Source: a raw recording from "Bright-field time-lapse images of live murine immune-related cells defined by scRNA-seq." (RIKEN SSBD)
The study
Single live mouse cells were filmed in bright field, then isolated with an automated cell picker and profiled by single-cell RNA sequencing, which gave each cell its type. One set covers three cell lines (T cell, leukemia, hematopoietic progenitor); the other covers primary CD4+ T, CD8+ T and B cells from blood.

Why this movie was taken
It is one recording of many, made to pair the live appearance of individual cells with a sequencing-based identity. This cell was assigned to the T cell line; the three lines were apparently imaged as a mixture (inferred from the file name). No treatment or control is recorded; medium, temperature and substrate are unknown. Greyscale transmitted light, one focal plane, Nikon Ti2-E, 20x objective, no fluorescent marker: brightness is optical contrast and depends on focus. 30 frames, 1 min apart, 0 to 29 min. Single panel, 32 x 32 µm, enlarged 4x from 100 x 100 pixels, so fine detail is limited (0.08 µm per pixel as shown); fixed contrast, no frames averaged or dropped. The crop appears re-centred on the cell in each frame, so travel across the dish cannot be read.

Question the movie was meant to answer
What do the outline, shape and internal texture of this cell look like over 29 min, and do they change?

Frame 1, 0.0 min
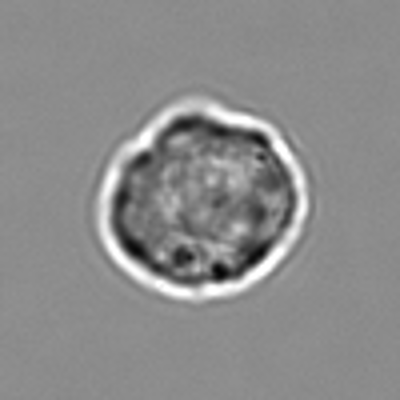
This is a single living mouse cell, later assigned by its RNA to the T cell line. A cultured T line cell usually resembles a proliferating lymphoblast: a large nucleus fills most of it, and a thin rim of cytoplasm holds mitochondria, vesicles and lipid droplets. Beneath the membrane, a cortex of actin and myosin sets the shape. In other lymphocytes, local cortical weakening or membrane detachment lets internal pressure push out a bleb, while actin polymerization drives ruffles and lamellipodia. The recording asks how much outline and texture vary over half an hour in a cell of known identity, without any recorded stimulus.

At the start the cell is rounded and compact, about 15 µm across, large for a lymphocyte and consistent with a growing line cell. An unbroken refractile edge and a well-textured interior suggest an intact membrane, though bright field alone cannot prove viability. The cortex is not evenly tensed: one broad, low bulge rises between shallow indentations, probably a bleb or ruffle, while the opposite side is smoothly curved. Dense granules cluster in the cytoplasm on that smooth side, possibly lipid droplets or lysosomes. The mottled centre is probably nucleus, but no nuclear boundary is clear and I see no sign of division.

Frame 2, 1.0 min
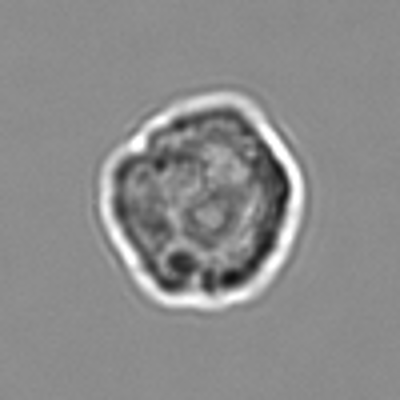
The T line cell is actively reshaping its cortex: within a minute its rounded outline has become angular, with straighter sides meeting at blunt corners. The earlier bulge has broadened into a wide cap. The shallow indentation on one flank has been smoothed out, while the one on the other flank persists as a sharper notch, perhaps where the cortex is locally more contracted. Overall size is nearly unchanged, with a slight lengthening toward the cap, so the cell is probably redistributing its contents rather than swelling. A typical bleb is rounded and initially clear; this broad, textured cap looks more like a wide protrusion, driven by actin growth, internal pressure or both.

The dense granules remain on the side opposite the cap, which argues against a large roll of the cell. A pale, ringed patch is now distinct near the centre, possibly a nucleolus or nuclear fold, although a small focus shift could also have revealed it.

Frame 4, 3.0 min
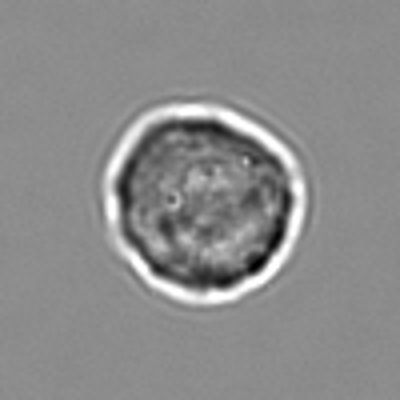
The T line cell retracts its broad cap and rounds up, as if cortical tension were evening out around it. The change is stepwise: at 2 min the cap is lower but its flank notch persists, and the opposite, granule-bearing side briefly forms a low bulge between shallow indentations. By 3 min both irregularities have largely merged into a smooth contour with one flattened flank. The projected cell is only slightly shorter, so this fits reshaping rather than volume loss. Actomyosin contraction, with actin refilling and retracting the protrusion, is the probable cause; no marker shows it directly.

The large dense granule has left the focal plane by 2 min, while a small ringed granule and a bright speck beneath the cap-side flank persist to 3 min. Organelle movement, tilting of the cell or a focus shift could explain this. The pale central patch has also vanished, which weakens my suggestion of a nucleolus or nuclear fold.

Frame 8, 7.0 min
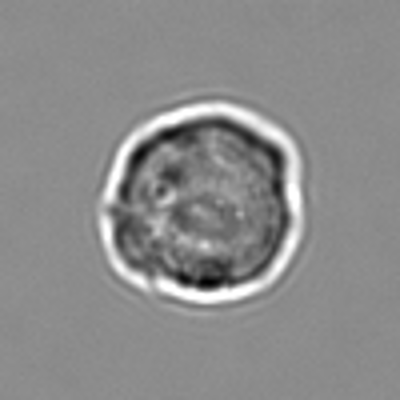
The T line cell's quiet, rounded state was brief: its cortex starts deforming again and forms protrusions at shifting sites. At 4 min the side opposite the old cap bulges between notches; by 5 min that side is smooth and a new bulge stands on the cap side. At 6 min a notch cuts the intervening flank, and by 7 min a broad lobe lies there between two sharp indentations. Each minute brings a new arrangement, while overall size hardly changes. This fits local cortical weakening and pressure-driven bulging, followed by actomyosin recovery, though ruffling remains possible. The lobe's granular interior suggests that cytoplasm has entered it. No lasting front is evident.

From 5 min the main dense granules stay near the same flank, which argues against a large in-plane roll explaining the shifting bulges, although changes in focus or tilt remain possible. A central oval, 4 to 5 µm across, is back by 4 min and clearest at 5 and 7 min, making a nucleolus or nuclear fold plausible again after my earlier doubt.

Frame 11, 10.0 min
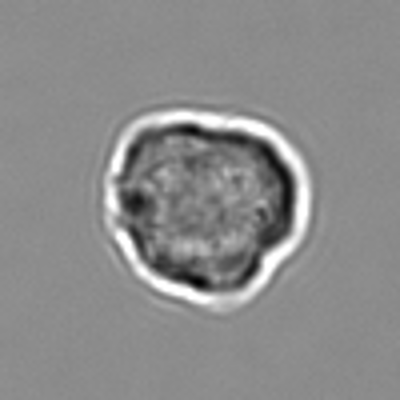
The T line cell's cortex becomes more active: each protrusion is replaced within about a minute by another elsewhere. By 8 min the 7-min lobe has largely retracted, while the opposite flank has pushed out a faint-edged bulge and a blunt corner joined by a nearly straight side. By 9 min these have rounded into a broad, continuous-edged shoulder, and a cluster of small scalloped bulges has formed on the flank above the old lobe. These are largely smoothed away by 10 min, when a deep indentation on the opposite flank sets off a new lobe. The small rounded bulges favour blebbing; the faint-edged one could be a thin ruffle, so both processes may operate. In other cells a bleb swells for about 10 to 30 s and retracts over 1 to 2 min [PMC4632591], so sampling probably misses steps. The reversals and preserved size weigh against progressive apoptotic breakup.

A dark, rounded body, perhaps a lipid droplet or lysosome, changes position along the old lobe's flank and lies near the membrane at 10 min; organelle transport, cytoplasmic flow or partial rotation could explain this. The central oval is no longer distinct, leaving its identity unresolved.

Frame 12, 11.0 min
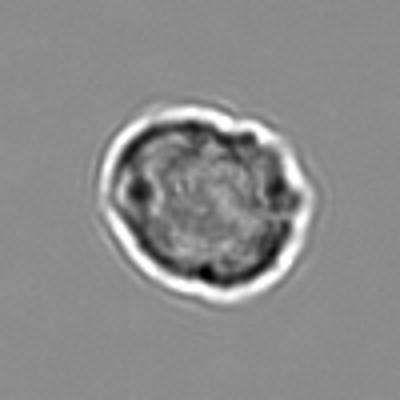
The T line cell repairs one indentation while its cortex gives way again nearby. Within a minute, the deep cleft beside the 10-min lobe has been smoothed out and the lobe absorbed into a rounded contour. Farther along the same flank, a fresh notch now sets off a low, irregular bulge ending in a blunt, faint-edged corner. A thin dark arc runs inward from the notch beneath this bulge. It may mark cortex left behind as the membrane detached, which would favour blebbing, but a membrane fold or the nuclear edge could look similar. The cell is slightly longer and narrower with little change in projected size, consistent with contents being redistributed under pressure.

The dark, rounded body on the far flank stays near its earlier position, but the membrane now lies farther from it, so the body is probably not fixed to the cortex. A second dark body appears inside the new bulge, perhaps an organelle carried in by cytoplasm or brought into focus.

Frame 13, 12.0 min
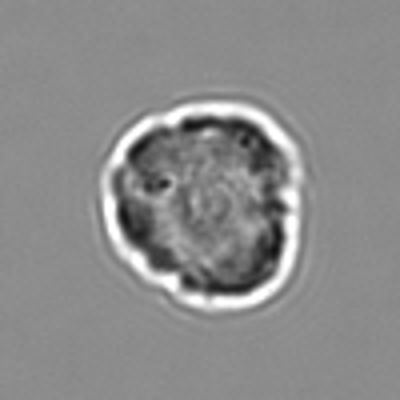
The T line cell takes back the bulge on the flank it had just deformed, while its cortex buckles at several places at once. The 11-min notch and faint-edged corner have merged into a broad, rounded contour, but a sharp indentation now lies farther along that side. Three more indentations divide the opposite, granule-bearing side into low, wide lobes. Until now one or two protrusions usually dominated; here, contraction and yielding seem more widely distributed, probably through local differences in actomyosin tension. The cell has lost its elongation without obvious shrinkage, and no single front has formed.

The dark arc beneath the bulge disappears with it, which fits transient cortex or a membrane fold better than a nuclear edge, though focus may also have changed. The dark body I treated as one organelle now resolves into two adjacent granules, so it was probably a small cluster, perhaps lipid droplets or lysosomes. A faint central oval is visible again, still possibly a nucleolus or nuclear fold.

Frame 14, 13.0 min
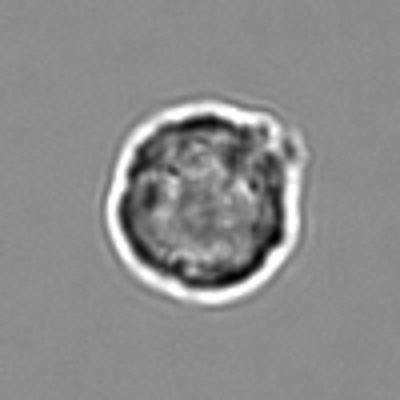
The T line cell now concentrates its deformation at one site after a minute of widespread buckling. The three indentations on the granule-bearing side have largely smoothed out and the sharp notch opposite is gone, so cortical tension has probably evened out over most of the cell. On the shoulder above that former notch, however, the membrane has pushed out a small, uneven, faint-edged protrusion, only about 1 to 2 µm beyond the main contour. The bright boundary is broken and folded there, with a dark spot in the outer knob. A small bleb cluster or a thin ruffle could look like this; its irregular, low-contrast edge leans toward a ruffle. A shed fragment seems less likely, since the knob still touches the cell. Projected size is only slightly smaller, a difference that rounding or focus could explain.

Where the granule pair lay, a larger elongated body and a smaller one now sit farther apart, consistent with organelle movement or a different focal depth. The central oval is again indistinct.

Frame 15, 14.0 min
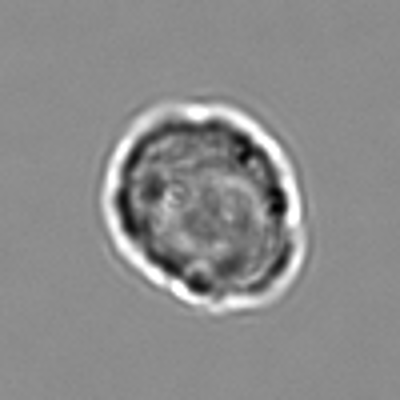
The T line cell takes back its uneven knob within a minute and yields farther along the same flank. The shoulder that carried the knob is now a smooth, gently curved edge. No loose fragment is visible nearby, which supports retraction over shedding. Below it, a broad, smooth bulge has formed between a flank indentation and a notch at the adjacent end, lengthening the cell toward the bulge. A thin, pale arc runs inside the bulge, roughly 2 µm from its outer edge and near the former contour. It could be cortex left behind as the membrane detached, making a bleb plausible here, but it could equally be the edge of the nucleus or a membrane fold.

Dark clumps now lie against the membrane beneath the former knob, possibly organelles or folded cortex left by retraction. The larger granule on the far side stays nearly in place, now beside a ringed body, so a large in-plane roll again seems unlikely; focal depth may have changed.

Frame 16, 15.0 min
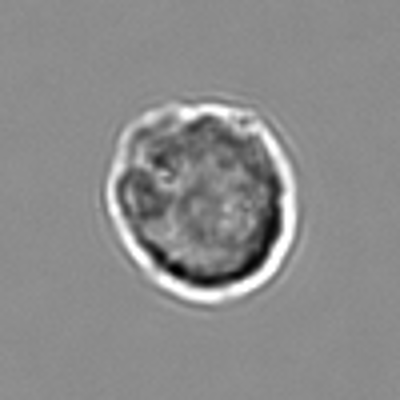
The T line cell retracts its broad bulge and rounds up at that end, while its cortex becomes irregular across the opposite side. The flank indentation and end notch that framed the bulge have merged into one smooth, nearly continuous curve, probably through actomyosin recovery. The projected area falls by about 8%, more than in most steps, so some contents may have moved out of the focal plane. The thin arc disappears with the bulge, which weakens the nuclear-edge reading and favours transient cortex or a membrane fold. The dark clumps under the former knob are also gone, as expected if they were folded cortex, though a focal shift could hide organelles.

Opposite, a wide, faint-edged zone lies between a notch and the granule-bearing flank. Its outline has barely advanced, so a thin ruffle or shallow bleb is more likely than a full lobe. A small, folded pocket with a dark spot also interrupts the shoulder near the 13-min knob, suggesting that this region may yield repeatedly.

A small dark granule and a ringed body lie 1 to 2 µm nearer the faint zone, but a broad grey patch now sits beside them under the membrane and could instead be the earlier granule out of focus. Cytoplasmic flow, rotation and tilt all remain possible.

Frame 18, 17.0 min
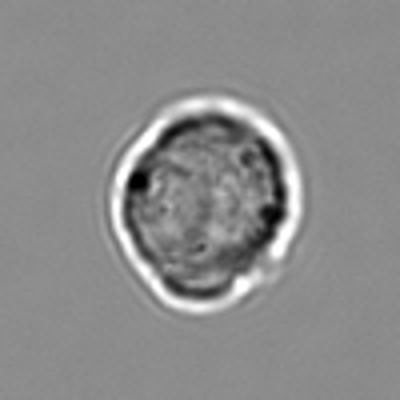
The T line cell reopens the end it had just rounded up, pushing out a broad cap by 16 min and narrowing it by 17 min. A dark curved band crosses the cap's base 2 to 4 µm behind its edge, roughly 1 to 2 µm deeper than the 15-min margin. Cortex left behind as membrane detached would fit if it had also contracted inward, so blebbing is possible, but a membrane fold or the edge of the nucleus could look the same. By 17 min the band has faded and a narrower bulge remains, perhaps because actin is rebuilding the cortex there. Beside it, a small faint-edged knob interrupts the boundary; it may be a secondary bleb or a ruffle.

Opposite, the faint zone first forms a blunt corner and then smooths out, and the shoulder pocket is gone by 16 min. The cell is only about 1 µm longer, with little change in width.

A dark body now sits against the granule-side membrane at 16 and 17 min, and another against the opposite membrane. The first may be the 15-min granule carried outward, or another organelle brought into focus.

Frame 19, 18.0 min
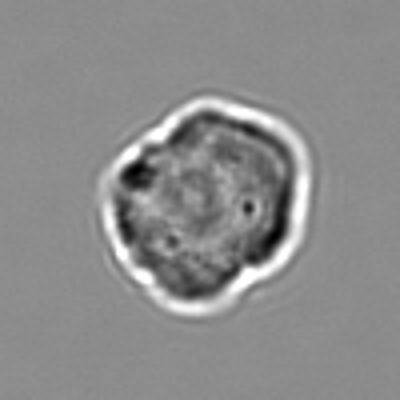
The T line cell yields at several sites at once, turning its rounded outline into an angular one within a minute. One flank swells into a broad, smooth shoulder, the granule-bearing side pushes out a blunt, faint-edged corner, and the old cap persists as a low lobe between two notches. The cell is about 1.5 µm wider but no longer, and its projected area is about 8% larger, so contents are probably redistributed with slight flattening. As at 12 min, local differences in actomyosin tension are a likely cause. A thin pale arc beneath the shoulder, near the earlier contour, fits detached cortex and blebbing, though a fold could look similar. The faint knob beside the cap has gone, leaving a continuous edge and a notch, consistent with retraction.

The dark body now looks broader and lobed inside the new corner, suggesting a granule cluster. A ringed granule appears about 4 µm inside the opposite margin, roughly 2 µm deeper than the dark body seen on that membrane a minute earlier; it has either moved inward or come into focus. The pale central patch returns within a darker ring, keeping a nucleolus or nuclear fold possible.

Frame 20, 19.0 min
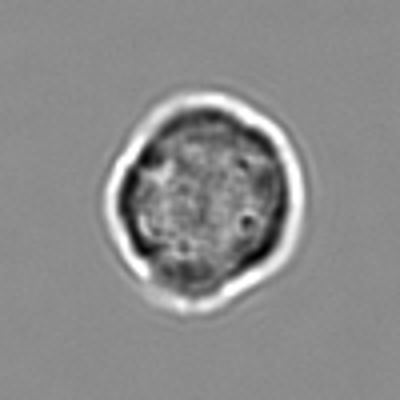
The T line cell pulls in most of the deformation it had just spread around its outline, and begins yielding elsewhere. The blunt corner on the granule-bearing side retracts into a smooth curve and the broad shoulder opposite draws in, leaving the cell almost 1 µm narrower with little change in length. Between them, at the end away from the old lobe, a flank that was straight and notched has filled out by about 1 µm. Recovery of actomyosin tension at the first two sites, with contents pushed toward a weaker one, is a probable cause.

The old lobe persists, but one side has become faint-edged beside a notch, and a dark band lies across its base. This could be a fresh bleb with cortex left behind, a ruffle or a fold.

The dark, lobed body shrinks as the corner retracts, so part of what I called a granule cluster at 18 min may have been folded cortex. Two ringed granules persist, each shifted about 1 µm, while the central ring is lost, possibly through tilt or focus.

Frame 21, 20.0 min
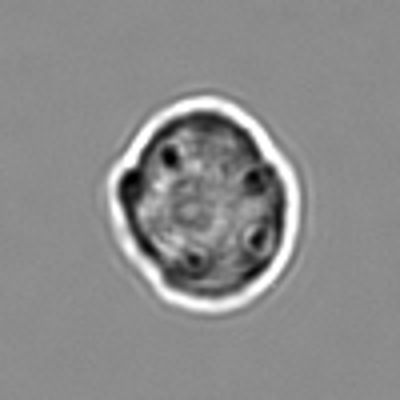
The T line cell reseals the weak edge of its old lobe, while its opposite end draws into a narrower dome. The faint-edged stretch becomes continuous again and the dark band across the lobe's base fades. One flanking notch persists, but the other smooths out, fitting cortex rebuilt under a bleb better than a lasting fold. Both flanks now step inward at the dome's base, above a small dark-filled shoulder on the granule-bearing side. Stronger actomyosin contraction around the dome is a probable cause; these shallow steps are not evidence of division. The outline is only slightly narrower.

Three granules shift about 1 µm in a similar direction relative to the cell's centre, toward the old lobe and away from the granule-bearing side, suggesting bulk flow or tilt rather than independent transport. Beside the new shoulder, a distinct dark granule has separated from the edge, so the earlier dark body probably did contain an organelle as well as any folded cortex. All of the granules look darker, perhaps from a focus shift, which may also have restored the central ring.

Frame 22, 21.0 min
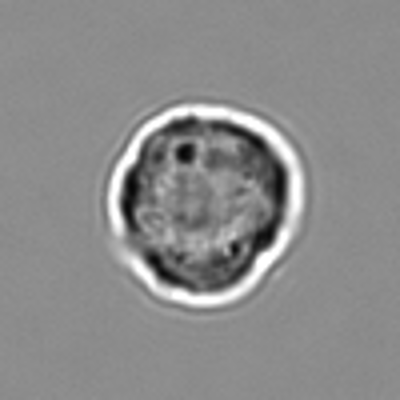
The T line cell relaxes its dome and becomes rounder, while its old lobe is pinched more clearly. The dome broadens and drops, and the dark-filled shoulder merges into the curve, leaving the cell about 1 µm shorter and hardly wider. Contents have probably been redistributed as cortical tension evened out. At the other end, the lobe now lies between two indentations. The one on the granule-bearing side has a faint, broken edge, perhaps a small bleb, ruffle or fold.

If neighbouring granules are matched correctly, the one under the dome and the two near the lobe have moved 1 to 2 µm in opposite directions, consistent with a turn of roughly 15 to 20 degrees. The lobe's granule-side notch shifts the same way, so the whole cell may have rotated slightly; circulating cytoplasm is an alternative. Some apparent relocation of deformation may therefore be rotation. The granule on the far flank is lost and the central ring is again indistinct, so tilt or a focus change probably contributed too.

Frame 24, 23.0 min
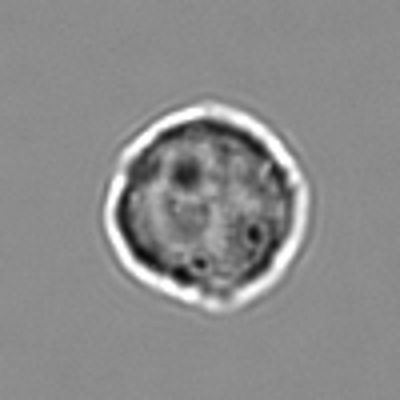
The T line cell first lengthens, then draws back into a broader, angular form, so its cortex is again yielding at different sites each minute. By 22 min the notches that pinched the old lobe have smoothed out, while a faint-edged bulge forms between the dome and the granule-bearing flank; the cell is about 1 µm longer and slightly narrower. By 23 min that bulge has mostly retracted, leaving a notch with a grey zone inside it. A folded indentation now lies opposite, and a small broken-edged tip marks the old lobe's end, probably a young bleb or ruffle. Shifting actomyosin tension would explain both steps.

By 22 min the dome granule has swung about 30 degrees further in the sense of the 21-min shift, while the clearest lobe granule hardly moves. From 22 to 23 min both swing back 2 to 3 µm, by roughly 30 to 45 degrees if matched correctly, to nearly the bearings they held at 20 min. The cell, or its cytoplasm, therefore seems to rock to and fro rather than turn steadily, and the unequal angles leave room for internal flow. The dome granule blurs, suggesting a depth change too, while the central oval becomes distinct again.

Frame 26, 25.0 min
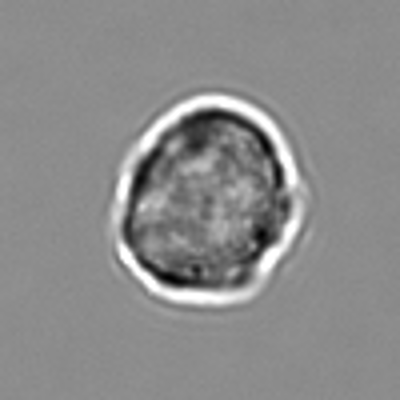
The T line cell spreads its cortical yielding over several blunt corners at 24 min, then draws most of them in and becomes dome-shaped by 25 min. The broken tip at the old lobe first reseals into a blunt corner, then flattens into a broad base, while the dome's flat top rounds into a smooth cap. Meanwhile, the flank opposite the granule-bearing side caves in near the base, beside a small, faint-edged bulge. Local actomyosin contraction beside a weaker patch of cortex would explain this pairing; the bulge could be a bleb or a thin ruffle. The cell ends about 1 µm narrower and hardly longer, with no obvious volume loss.

The apparent turn does not continue: likely matches to the two lobe granules end within about 1 µm of their 23-min positions. The dome granule seems to become a diffuse dark patch 2 to 3 µm nearer the dome edge by 24 min, so cytoplasmic flow, tilt or a depth change fits better than further in-plane rotation. The central oval is lost again.

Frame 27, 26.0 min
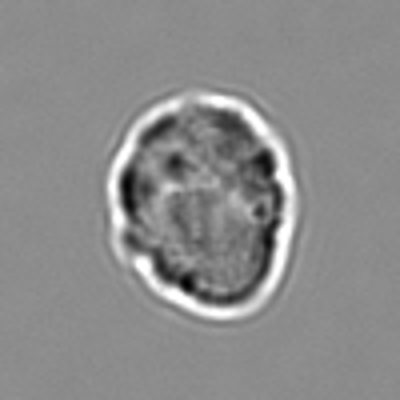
The T line cell fills out its flat base and becomes an egg-shaped body, more than 1 µm longer but hardly narrower. The sharp indentation and faint-edged bulge on the far flank smooth out, leaving only a slight step. On the granule-bearing side, a similar pair now appears: a notch with a faint bulge beside it. The dome's cap also has a short faint stretch, perhaps a weak patch of cortex or a thin ruffle. Projected area rises by about 8%, so squeezing by the flanks alone does not explain the new length; contents have probably also moved into this plane from above or below, through flattening, tilt or a turn.

The dome's diffuse patch is now a distinct dark spot about 2 µm deeper, and a ringed granule lies inside the far flank. These nearest matches do not share one direction, which would favour internal flow or depth change. A turn of about 60 degrees is a real alternative, because it brings the mottled interior and the dark bodies near the membrane into better register than no turn does. A smoother, finely textured region now occupies the base half, possibly the nucleus, with most granules around its edge.

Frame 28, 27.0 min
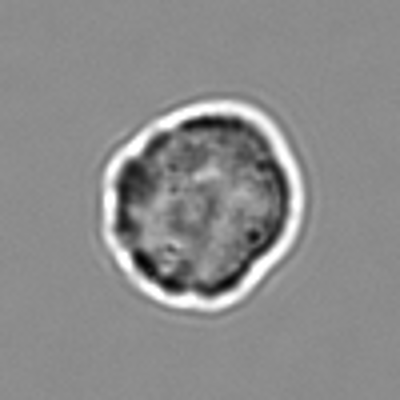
The T line cell relaxes its egg shape and rounds up, about 1.5 µm shorter and 1 µm wider with nearly unchanged projected area. Cortical tension has probably evened out, letting contents move from the ends into the flanks. On the granule-bearing side, the notch and faint bulge are replaced by a continuous edge and a low, broad lobe. The faint stretch of the dome's cap also reseals, consistent with actin rebuilding a weak patch or a ruffle folding back. The opposite flank now curves slightly inward near the base, so tension is not fully even.

The ringed granule on that flank lies about 2 µm nearer the base, while the dark spot under the dome is replaced by two tiny dots near its old position. This fits local flow and a depth change better than a rigid in-plane turn. The central oval returns and the smooth base region loses its clear limits, which weakens my reading of that region as the nucleus.

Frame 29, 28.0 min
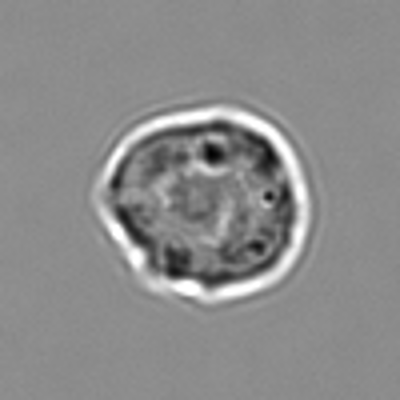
The T line cell's brief rounding gives way to a wider, angular form as its cortex yields again on the granule-bearing side. That flank draws out into a blunt, faint-edged corner, and between it and the base a straight stretch ends in a small, broken-edged bulge, which could be a bleb or a thin ruffle. The opposite flank loses its inward curve and fills out. The cell is about 1 µm shorter from dome to base and just over 1 µm wider, so its contents have probably been redistributed by uneven actomyosin tension rather than increased.

A dark body nearly 2 µm across, with a pale rim, now lies beneath the dome, and two smaller dark granules line the far flank where one was clear before. A large lipid droplet or lysosome could look like this. Because it appears within a minute, movement into focus is more likely than new formation. The central oval stays close to its earlier place while its surroundings change, which modestly supports a nucleolus or nuclear fold.

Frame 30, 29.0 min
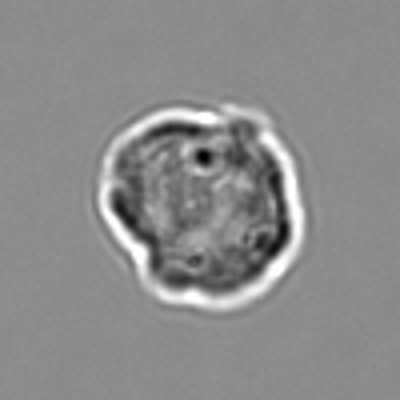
The T line cell ends the recording as active as before, taking back one protrusion while its cortex yields at another site. The blunt corner on the granule-bearing flank retracts into a rounded shoulder, and the small broken-edged bulge near the base fills into a wider, continuous-edged lobe between two indentations. This fits a bleb that expanded and rebuilt its cortex. On the dome's far shoulder, a new faint-edged protrusion interrupts the boundary, with a dark streak running inward from it; a young bleb, ruffle or fold could look like this. The cell is slightly narrower and longer, again suggesting redistribution of contents.

The dark body under the dome persists within about 1 µm, now sharply ringed, supporting a real organelle. The central oval is indistinct, leaving its identity unresolved.

Over 29 min, the outline and texture changed almost every minute while size stayed similar, with no lasting front, division or progressive breakup visible.

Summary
A T line cell is held in shape by an actomyosin cortex under its membrane. Where the cortex weakens or detaches, internal pressure can push out a bleb until actin and myosin rebuild it; actin growth can also raise thin ruffles. No marker shows these molecules here, so the mechanism is inferred from shape.

The cell began rounded, about 15 µm across, with one broad bulge (0 min). It became angular at 1 min and rounded up by 3 min. From 4 min, protrusions formed and retracted at changing sites, mostly within a minute or two; the main exception was one end lobe that stood out, in varying form, from 16 to 22 min. Deformation was sometimes focused (11, 13, 16 to 17 min) and sometimes spread around the outline (12, 18, 24 min). Dark granules shifted by 1 to 3 µm; from 20 to 22 min they swung one way around the centre, and by 23 min they had swung back. The cell was still active at 29 min, with a lobe between two indentations and a fresh faint-edged protrusion. I saw no lasting front, division or progressive breakup.

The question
The movie answers this clearly for outline and shape, and partly for texture. The cell is roundish and slightly irregular, about 15 µm across, with a mostly continuous refractile edge interrupted by short faint stretches. Its outline changes almost every minute and keeps little resemblance to itself after two, while projected area stays within about 168 to 190 µm²: bulged at 0 min, notched and blunt-cornered at 11 min, capped at 17 min, angular at 23 min, lobed at 29 min. The interior is mottled, with a few dark, sometimes ringed granules. A central oval or ring, 4 to 5 µm across at its clearest, recurs through the movie close to the cell's centre, which favours a nuclear structure, though the optics of a rounded cell could contribute. Texture changes too, but one focal plane cannot separate organelle movement from tilt or refocusing, and the nucleus is never clearly outlined. One cell cannot show which features mark T line identity: another T line cell in the dataset threw out and withdrew protrusions several micrometres long.

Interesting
1. The cortex yields repeatedly at changing sites without forming a stable front. This could be unpolarized blebbing in a weakly attached cell. I am confident of the reshaping, but only low to moderately of blebbing over ruffling: in primary cytotoxic T cells blebs were seen after Arp3 depletion and not in controls [PMC7028084]. Image labelled F-actin and membrane every few seconds, with myosin II and Arp2/3 inhibitors and an adhesive ICAM-1 surface. Arp2/3 inhibition should abolish ruffles but spare or increase blebs.

2. Thin pale arcs lay inside some bulges close to the earlier contour (14, 18 min), and a dark band lay deeper under the 16-min cap; those at 14 and 16 min faded within a minute. They may be cortex left behind as membrane detached; folds or the nuclear edge are alternatives. Confidence is low to moderate. A membrane dye with an F-actin reporter should show actin at the band and initially little beneath the bulge membrane.

3. Granules and a lobe notch shifted in the same sense at 20 to 21 min, but the granules returned to nearly their 20-min bearings by 23 min. This suggests rocking of the cell or to-and-fro flow of cytoplasm rather than steady rotation. Confidence is low, because matches across one-minute gaps are uncertain. Fast three-dimensional tracking of nucleus, lipid droplets and surface-bound beads would separate these: beads should turn with organelles only if the whole cell moves.

